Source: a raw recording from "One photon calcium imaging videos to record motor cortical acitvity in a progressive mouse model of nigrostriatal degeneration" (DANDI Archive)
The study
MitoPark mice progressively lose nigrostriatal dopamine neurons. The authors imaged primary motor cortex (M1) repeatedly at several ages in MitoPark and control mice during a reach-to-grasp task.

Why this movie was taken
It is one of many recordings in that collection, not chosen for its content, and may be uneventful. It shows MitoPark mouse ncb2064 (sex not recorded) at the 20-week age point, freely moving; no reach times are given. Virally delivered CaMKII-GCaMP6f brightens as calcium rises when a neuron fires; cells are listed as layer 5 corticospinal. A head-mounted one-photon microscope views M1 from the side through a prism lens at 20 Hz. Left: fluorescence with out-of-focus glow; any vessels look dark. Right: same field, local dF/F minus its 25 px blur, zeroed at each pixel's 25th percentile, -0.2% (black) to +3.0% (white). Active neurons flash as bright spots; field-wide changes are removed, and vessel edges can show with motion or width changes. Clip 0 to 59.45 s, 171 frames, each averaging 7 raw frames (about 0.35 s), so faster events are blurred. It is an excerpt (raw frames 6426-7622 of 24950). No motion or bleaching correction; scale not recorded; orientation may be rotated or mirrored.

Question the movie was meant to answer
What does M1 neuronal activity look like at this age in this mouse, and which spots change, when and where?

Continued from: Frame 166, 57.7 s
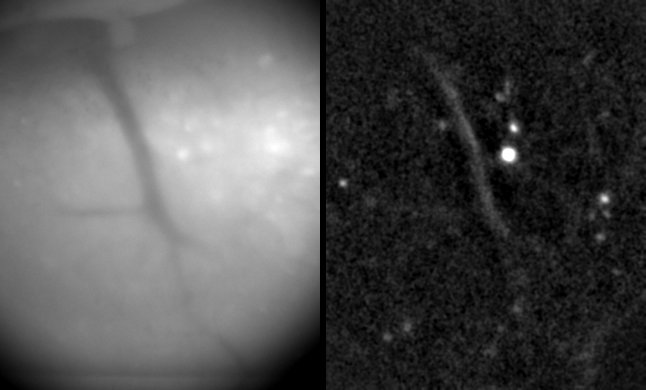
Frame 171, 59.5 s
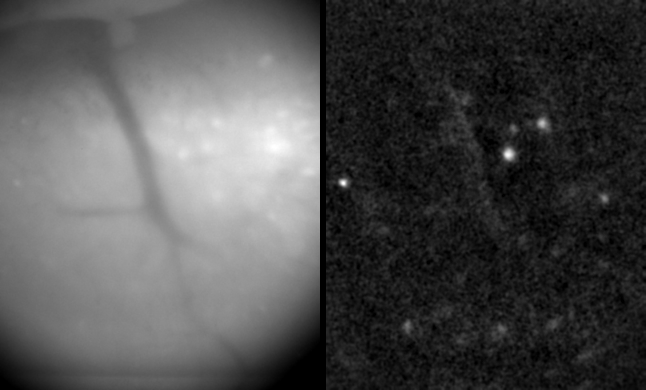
Firing starts to pass on again as the latest leader winds down. That neuron peaks at about 58.1 s, nearly 6% above baseline in the raw fluorescence, is already falling at 58.4 s and is still clear at 59.5 s, so its spiking probably slows after a burst of about 1-2 s. Its smaller neighbour fades earlier, and a soft glow between them at 58.4-58.8 s could be a process or a defocused third cell. Farther from the vessel, a new neuron emerges at 59.1 s and is stronger at 59.5 s. Across the vessel, the far-out cell dims by 58.8 s and then brightens sharply, suggesting a fresh burst. The far-out leader on the haze side keeps declining.

The vessel streak fades by 58.1 s and returns for one frame at 58.8 s, exactly when the tissue shifts sideways, so it reflects displacement rather than a change in vessel width. The weak spots toward the taper at 59.5 s are too brief to judge.

Over the minute, single-cell activity has been sparse and staggered, with some of the same neurons recruited again and again, beneath several field-wide rises that probably report pooled activity. On its own, this movie cannot link that pattern to dopamine loss.

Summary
Neurons listed as layer 5 corticospinal carry motor cortex output to the spinal cord. Their spikes let in calcium, which brightens GCaMP6f until pumps and buffers clear it. Over this minute, single-cell firing stayed sparse and passed between small subsets at about 1-5 s, 8-15 s and 16-20 s, with lulls at 5.6-7.7 s and near 15.7 s. The broadest recruitment ran from about 26.9 to 32.5 s, on both sides of the vessel. Activity then narrowed to one prominent neuron at 33.9 s, resumed modestly near 37 s and stayed low from 39 to 50 s. A far-out group led at 51-54 s, then cells nearer the vessel from 56 s. Many of the same neurons returned: one across the vessel burst at 38.5, 40.6, 43.4, 45.8, 51.4 and 56 s, and the far-out leader of 51-57 s had also fired near 19 s. The whole field also brightened by 1.3-2.2% at 7.0, 9.4, 11.2, 26.9, 29.7 and 31.1 s, probably from neuropil and out-of-focus cells, so the spot lull at 7.0 s was not a silent cortex. Signals rising over 1-3 s and declining over 1-3 s suggest repeated spiking that tapered off. Staggered timing within these shared rises probably reflects varied inputs within common drive.

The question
The movie answers this partly. At 20 weeks this mouse's M1 has many responsive neurons, firing sparsely and asynchronously. The clearest changes are compact spots with raw-fluorescence matches: the haze-side neuron at 28.3-31.1 s, the side-branch-level neuron at 31.8-33.9 s, the far-out leader, which climbs to about 7.6% at 54.2 s, and the vessel-side neuron at 56.7-59.5 s. The frames at 29.7 s and 42.0 s contrast broad recruitment with a lull. Vessel streaks follow small tissue displacements, and spots near the tapered end remain uncertain. One-minute clips from a control mouse at 20 weeks and from this mouse at 14 weeks also show scattered flashes and field-wide rises of about 2%, so neither feature alone marks dopamine loss. Without reach times or enough animals, activity cannot be tied to movement or disease.

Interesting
1. Neighbouring neurons sometimes trade dominance, as at 36.4-37.1 s and 51.8-52.8 s. Both exchanges remain in the raw fluorescence, so they are not made by subtracting the local blur. This could mean distinct inputs or local inhibition. Confidence is moderate for separate cells and low for inhibition. Demixed traces tested against shuffled timing would check it; silencing interneurons would test inhibition.

2. Several neurons stay bright for seconds, such as the far-out leader, whose signal climbs for over 3 s and halves in about 2 s. This could be sustained spiking related to posture or movement. Confidence is moderate for prolonged spiking and low for its cause. Spike inference at 20 Hz, with synchronised video and electrophysiology, would test it, alongside controls and younger MitoPark mice.

3. Field-wide brightening comes in bouts, some with tissue displacement (7-10 s, 30-32 s) and one, at 26.9 s, with little. It could be movement- or arousal-linked population calcium. Confidence is low to moderate: large background fluctuations are intrinsic to one-photon recordings [PMC5871355], and blood or lamp changes are not excluded. The vessel's dark contrast deepens with these rises, whereas its bright streaks, as at 42.0 s, follow displacement. Behavioural video, motion correction and a calcium-independent reference channel would separate these.

